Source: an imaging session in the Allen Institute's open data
# What visual cortex does when the gratings stop

In the most superficial visual neurons of this mouse, a blank screen did more than the pattern it replaced. A grating shown over and over barely moved their average activity. When one grating was left out, they became more active than they did for any of the oddball gratings. Across four depths and two visual areas, about a third of all neurons climbed during such a pause.

This looks like surprise, but it behaves more like release from suppression. The climb follows the end of the last grating and fills long pauses even when they are commonplace. Its strength does depend on history, and it grew over half an hour of monotony.

The mouse also supplied an experiment of its own. Its eye repeatedly jumped and drifted back, so the "identical" grating kept landing in different places on the retina. Neurons in primary visual cortex shifted their timing with it, and neurons one area further on shifted much less.

## The circuit and the experiment

Primary visual cortex (V1) receives input from the thalamus mainly in layer 4, passes it up to layers 2 and 3, and sends it on to neighbours such as the lateromedial area (LM). Both areas respond less to what is repeated and more to what is rare. It is debated whether this reflects a comparison with a prediction, or simply adaptation and recovery.

A 103-day-old male mouse expressed the calcium indicator jGCaMP8s, concentrated in cell bodies, in excitatory and inhibitory neurons alike. The two classes cannot be told apart here. For 73 minutes, 1,236 neurons in V1 and 984 in LM were imaged about nine times a second, at nominal depths of 60, 200, 325 and 410 µm. These probably span layers 2 to 5 and may be underestimates, since the top level held too many cell bodies for layer 1. Cells were smallest and most crowded at 200 µm, as in layer 4, and larger below.

Activity is given as the fractional change in fluorescence (ΔF/F), and differences in percentage points. Stimulus-specific activity appeared within about 0.1 s of the recorded stimulus times in all eight planes.

The mouse had no task and almost never ran, though it fidgeted on its disc about a tenth of the time. In the main, 27-minute oddball block, a full-screen drifting grating, the standard, appeared for 0.37 s every 0.70 s, with grey in between. It was shown 2,134 times. Four oddballs replaced it 35 times each: a grating turned by 45°, one turned by 90°, a motionless one, and an omission, which stretched the grey pause from 0.33 to 1.03 s.

Before and after came a mixed block with the same rhythm, in which 14 directions, motionless gratings and omissions were equally likely. After five minutes of back-to-back gratings, an irregular block showed the standard with pauses of varying length. The session ended with a continuous moving grating, a five-minute film shown twice, and small patches that mapped receptive fields.

## A third of the neurons climb when a grating is missing

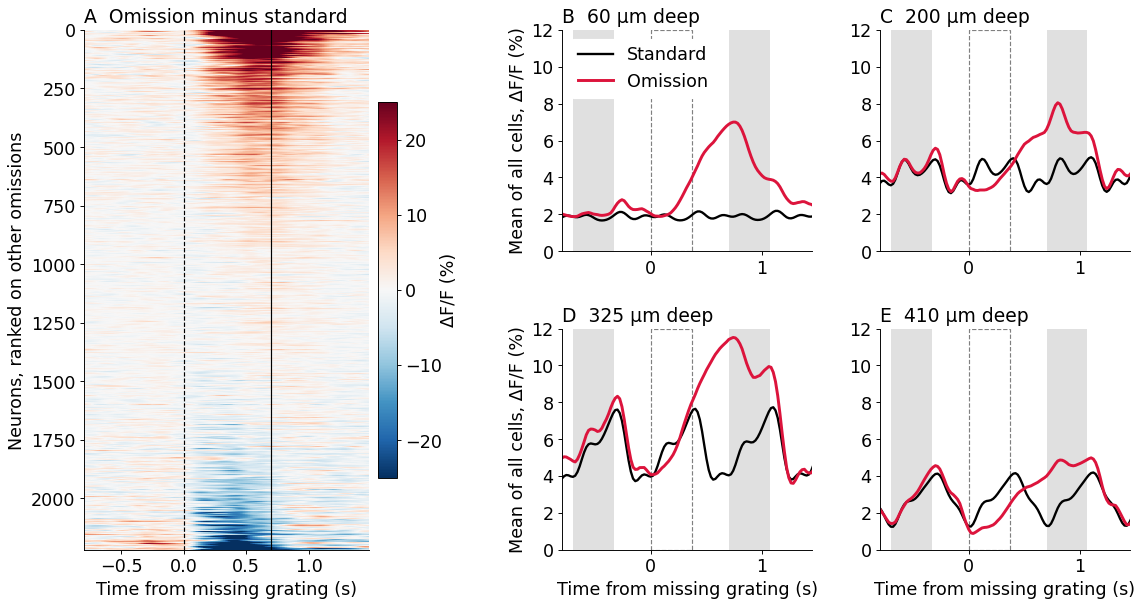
During an omission, 817 of the 2,220 neurons (37%) became reliably more active than on ordinary trials. I will call them gap cells. They made up 41% of V1 and 32% of LM. Their median excess over an ordinary trial was 8 points, and 322 of them exceeded 10 points. Another 366 neurons fell below their usual level, as cells deprived of their stimulus should. Panel A ranks the cells on half of the omissions and shows the other half. In panels B to E, grey bars mark gratings and the dashed box marks the missing one.

Gap cells were common at every depth, between 32% and 45% of neurons, although the deepest LM plane held only 18%. What changed with depth was their competition. At 60 µm the standard moved the average of all cells by less than 1 point, and the omission raised it by 5.3. No oddball grating raised it by more than 3.3. At 325 µm the standard gave 3.9 points and the omission 7.8. At 410 µm the two were nearly equal, 2.9 and 3.4.

The climb did not come from movement or a startle. It was as large on the 18 omissions when the mouse kept still, and the pupil did not respond (a change of 0.8 ± 0.9%). Fluorescence rose almost five times more in the cell bodies than in the surrounding mesh of fibres, the neuropil. The weakest gap cells are less certain. A stricter test of consistency kept 26% of all neurons. With all of the surrounding signal also subtracted, a harsh step, 56% of gap cells still passed.

In mice trained with familiar images, inhibitory neurons that express the peptide VIP ramp up during omissions (Garrett and colleagues, eLife, 2020). Gap cells are far too numerous to be VIP cells alone, so many are probably excitatory. They are also ordinary visual neurons in other respects: 71% were tuned to gratings, against 75% of the remaining cells.

## The climb is timed from the last grating

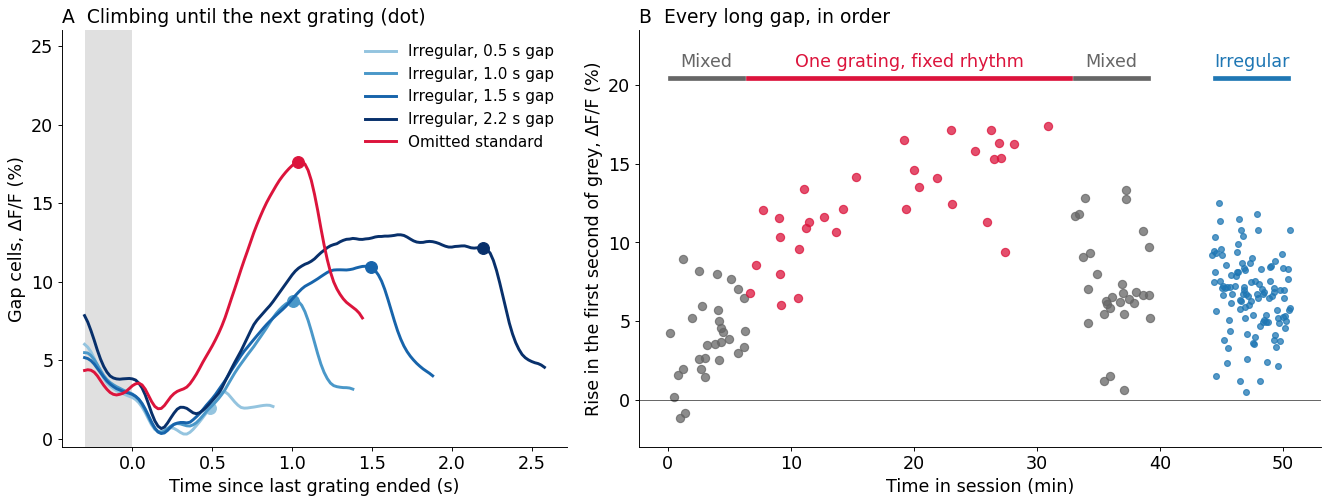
Gap cells reached their lowest point 0.16 to 0.18 s after a grating ended and had recovered only a little when the next was due. On ordinary trials that grating cut them off. On omissions they carried on, passing half height at 0.66 s and peaking at 1.04 s, just as the gratings resumed. This timing alone would fit either surprise or slow recovery.

The irregular block favours recovery (panel A). There, pauses of a second or more made up a third of all pauses, and there was no beat to miss. Gap cells followed one common path whatever the length of the pause. They levelled off after about 1.3 s, at 11–13% ΔF/F, and stayed there until a grating arrived. Three quarters of them climbed reliably in the longest pauses, against 15% of other cells.

This is not the brisk response that some neurons give when a stimulus ends. Only 74 cells (3%) had one of those, peaking 0.16 s after the grating vanished. Nor does it seem to be a steady liking for grey. During the five minutes of receptive-field mapping, when most of the screen was blank, gap cells averaged only 4% ΔF/F, although slow changes in baseline make that comparison rough.

Motion seems to help hold them down. While a motionless grating was on the screen, gap cells rose on average about as far as over the same stretch of an omission, 7.1 against 7.5 points. Moving oddballs allowed only 2.3 and 3.5 points. But the motionless grating and the omission favoured largely different gap cells (rank correlation 0.25), so some were probably responding to the still stripes. Nor is motion the only brake. When the motionless grating vanished, gap cells fell from 10% to 3% ΔF/F within 0.2 s, while in an omission they climbed on to 16%.

The likely mechanism is that a large pattern suppresses these cells when it moves or abruptly disappears, and that they overshoot as the suppression wears off. The suppression could be local inhibition or a withdrawal of input; calcium imaging cannot say which. Electrical recordings in trained mice point the same way: visual cortical firing ramps through an omission without a break at the expected moment (Nitzan and Buzsáki, Science Advances, 2025). This mouse showed similar behaviour with no task or reward.

## The climb grows steeper during monotony

A fixed recovery process would give the same rise in every one-second pause. It did not (panel B). Gap cells rose by 4.0 points in the first mixed block, 12.5 in the oddball block, 7.3 in the second mixed block and 6.7 in the irregular block.

The oddball block kept its advantage when pupil size was matched, and in the average of all neurons (3.1 points, against 1.8 and 1.7 in the two later blocks). In cells picked for their behaviour in the irregular block the advantage over that block was smaller, 15.7 against 11.0 points, so a fair range is 1.4 to 1.9 times. Context also affected which cells climbed. Those picked in the first mixed block rose about equally in the oddball and second mixed blocks, by 11.9 and 11.2 points.

The advantage built up slowly. Omissions gave 9.4 points in the first five minutes of the oddball block and 14.8 after the fifteenth minute (rank correlation with time 0.71, over 32 omissions). At 60 µm the rise more than doubled, from 5.5 to 12.2. It may have briefly outlasted the block: the four omissions in the following minute gave 11.4 points, and later ones 6.6.

Not all of this can be put down to repetition. The climb was already growing about as fast in the first mixed block. The pupil narrowed as the oddball block went on, although the trend survived allowing for that (correlation 0.59). The focal plane drifted by 6–10 µm over the session. Responses to visible gratings also grew between early and late trials, by 7–36%, compared with 57% for omissions. At 60 µm, gap cells were about 50% more active during gratings in the second mixed block than in the first. A steady drift, however, cannot explain why the climb shrank again once the oddball block ended.

My guess is that a long, dense run of one stimulus wears down the suppression it recruits, or makes the suppressed cells more excitable. A learned expectation of the rhythm could also strengthen the climb. The oddball block had both the most repetition and the rarest pauses, so this session cannot separate the two ideas.

## A drifting eye shifts the timing of V1 more than LM

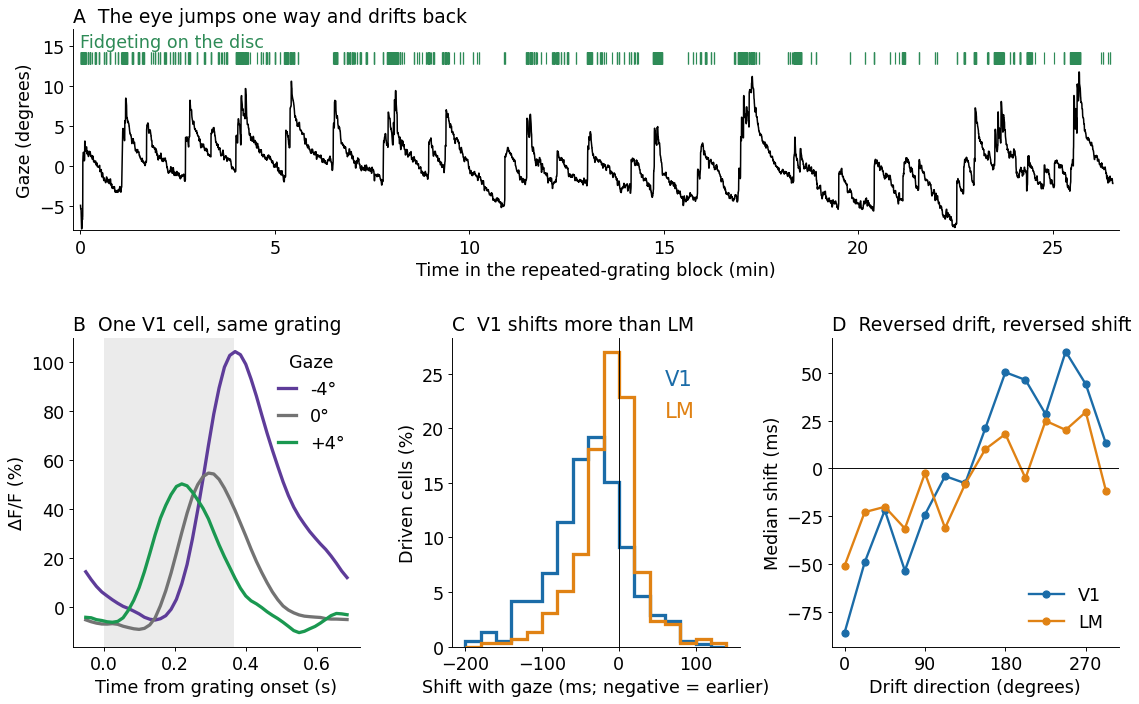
The mouse's gaze traced a sawtooth (panel A). During the oddball block the eye made 43 jumps in one direction, typically about 5°, and only a handful in the other. After each it slid back over tens of seconds. Of the 43 jumps, 93% came with a fidget, against 36% expected by chance. Saccades in head-fixed mice are known to accompany attempted head turns (Zahler and colleagues, eLife, 2021). Receptive fields moved across the screen with the eye, which provides the scale in degrees used here.

The middle 80% of gaze positions spanned nearly 8°. The stripes always started in the same place and travelled at 50° per second. A neuron that waits for a stripe to reach one spot on the retina should therefore respond about 150 ms earlier at one end of that range than at the other.

A few did just that. The V1 cell in panel B, one of the clearest, peaked at 0.37, 0.30 or 0.22 s depending on where the eye pointed. Most shifted less. Among 385 V1 cells driven by the standard, the median advance was 37 ms, and 39% advanced by more than 50 ms. Among 293 LM cells the median was 11 ms, and 15% passed 50 ms (panel C). With the gaze record slid out of register, at most 1% of V1 cells did so.

Gaze and pupil size rose together, so arousal is the obvious rival. But with gaze held constant, pupil size shifted V1 by less than 10 ms, and the gaze effect was unchanged when the mouse was still. Most tellingly, the effect reversed when the grating moved the other way (panel D). In the mixed blocks, strongly driven V1 cells responded 86 ms earlier for the standard direction and 50 ms later for its opposite. These sizes are rough, and can fall by half or more depending on which trials are counted, but the reversal remains. Arousal would not be expected to change sign with the direction of motion.

The probable explanation is the classical difference between simple cells, which care where the light and dark stripes fall, and complex cells, which pool over positions. This patch of LM seems to have pooled more. Cells that followed the film well gave a similar hint. When gaze matched between its two showings, they repeated themselves equally well in both areas (median correlations 0.44 in V1 and 0.45 in LM). When gaze differed by more than 6°, V1 fell to 0.27 and LM to 0.33, a difference that narrowed with pupil size matched. Some of what passes for noise in these neurons is a faithful report of a displaced image.

## Rare directions get a boost, but not at every depth

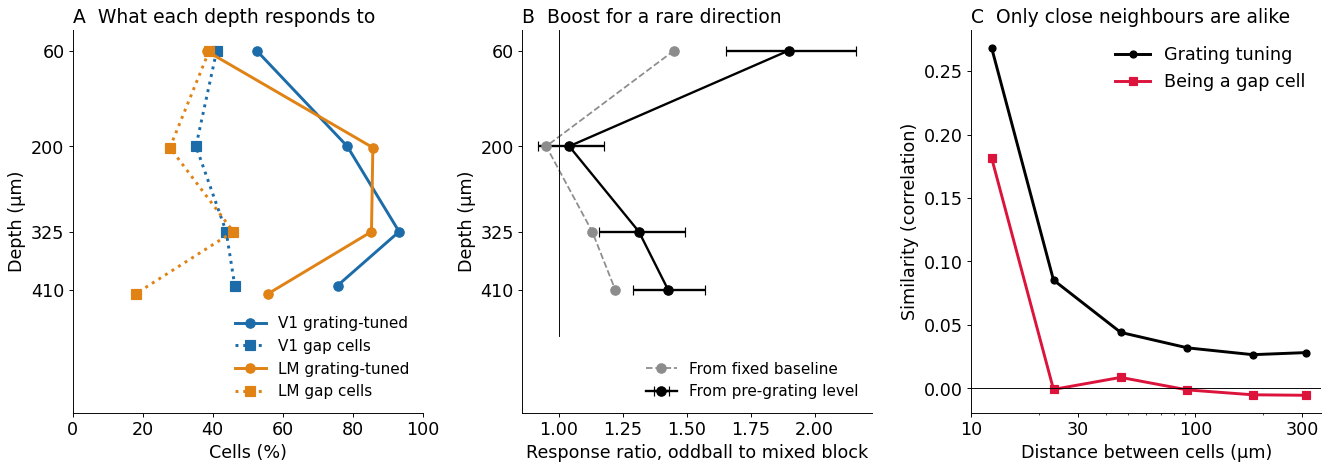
The familiar oddball effects were present. Cells driven by the standard responded only 56% as strongly as they did to the same grating in the mixed blocks. This adaptation was complete within the first minute, far faster than the growth of the climb. The 45° and 90° oddballs drew 1.22 and 1.33 times their mixed-block responses. The motionless grating gained nothing reliable (1.07 times).

The boost for turned gratings was uneven (panel B). It was 1.9-fold at 60 µm, absent at 200 µm (1.04), and 1.3- and 1.4-fold at the two deeper levels. V1 and LM showed this pattern separately. The top value rests on only 28 responses of a cell to a direction. All the ratios shrank when measured from a fixed baseline instead of the moment before the grating, to 1.45, 0.95, 1.13 and 1.22.

Electrode recordings have placed the enhancement of oddballs in layers 2 and 3 rather than layer 4 (Gallimore, Ricci and Hamm, bioRxiv, 2023). The two upper levels here agree if the small, crowded cells at 200 µm belong to layer 4, but not if they belong to layer 3. The boost may partly reflect rest, since cells that prefer a rare direction are also stimulated by neighbouring directions in the mixed block. Its strength at the top may reflect nearness to the feedback fibres of layer 1, but this is a guess.

## Few neurons are unresponsive

Gratings alone would make the top level look half deaf. Only 47% of its cells were tuned to them, against 82% at 200 µm, 90% at 325 µm and 66% at 410 µm (panel A). Small patches revealed a receptive field in 17% of cells at the top and 64% at 325 µm. Fidgeting followed a similar profile, raising average activity by 4–5 points at 325 µm and by less than 1 at the top.

The film reached almost everyone. It drove repeatable activity in 92% of all neurons and 85% of those at the top, and the overall share fell only slightly with the neuropil signal removed. Many responses were weak: the median correlation between showings was 0.19 at the top and 0.35 at 325 µm. Of 461 cells with neither grating tuning nor a mapped field, 76% followed the film.

The film's onset briefly tripled average activity, from 5% to 16% ΔF/F, and widened the pupil by half, perhaps partly through a change in brightness. By contrast, the end of 27 minutes of one repeated grating produced no surge at all. Each of these transitions happened only once.

Just 89 cells (4%) failed the tests with gratings, patches, film and omissions. Even among these, 56 were weakly modulated by the rhythm of the standard. They were dimmer than other cells and 69 of them lay in two LM planes, so poor signal may explain much of their silence. The rest of the apparently unresponsive population probably just needed a richer stimulus. Cells too quiet to be detected at all are missing from these counts.

## Gap cells are scattered among the rest

Gap cells formed no patches (panel C). In V1, a cell 15–30 µm from a gap cell had a 40% chance of being one too, the same as a cell more than 240 µm away. Grating tuning was only slightly more local. Its correlation between cells was 0.09 at 15–30 µm and about 0.03 beyond 60 µm.

Cells closer than 15 µm were much more alike (0.27), but at that distance cell bodies touch and their light can mix. Cells lying above one another in different planes showed no sign of being the same neuron seen twice.

Whether a neuron follows the standard or fills the pause therefore probably depends on its own connections or cell type, not on its neighbourhood. In this one mouse, each small piece of cortex held both kinds. One reported the stripes, with a timing that in V1 depended on where the eye pointed. The other climbed once the stripes had gone, and did so more strongly after a long run of sameness.

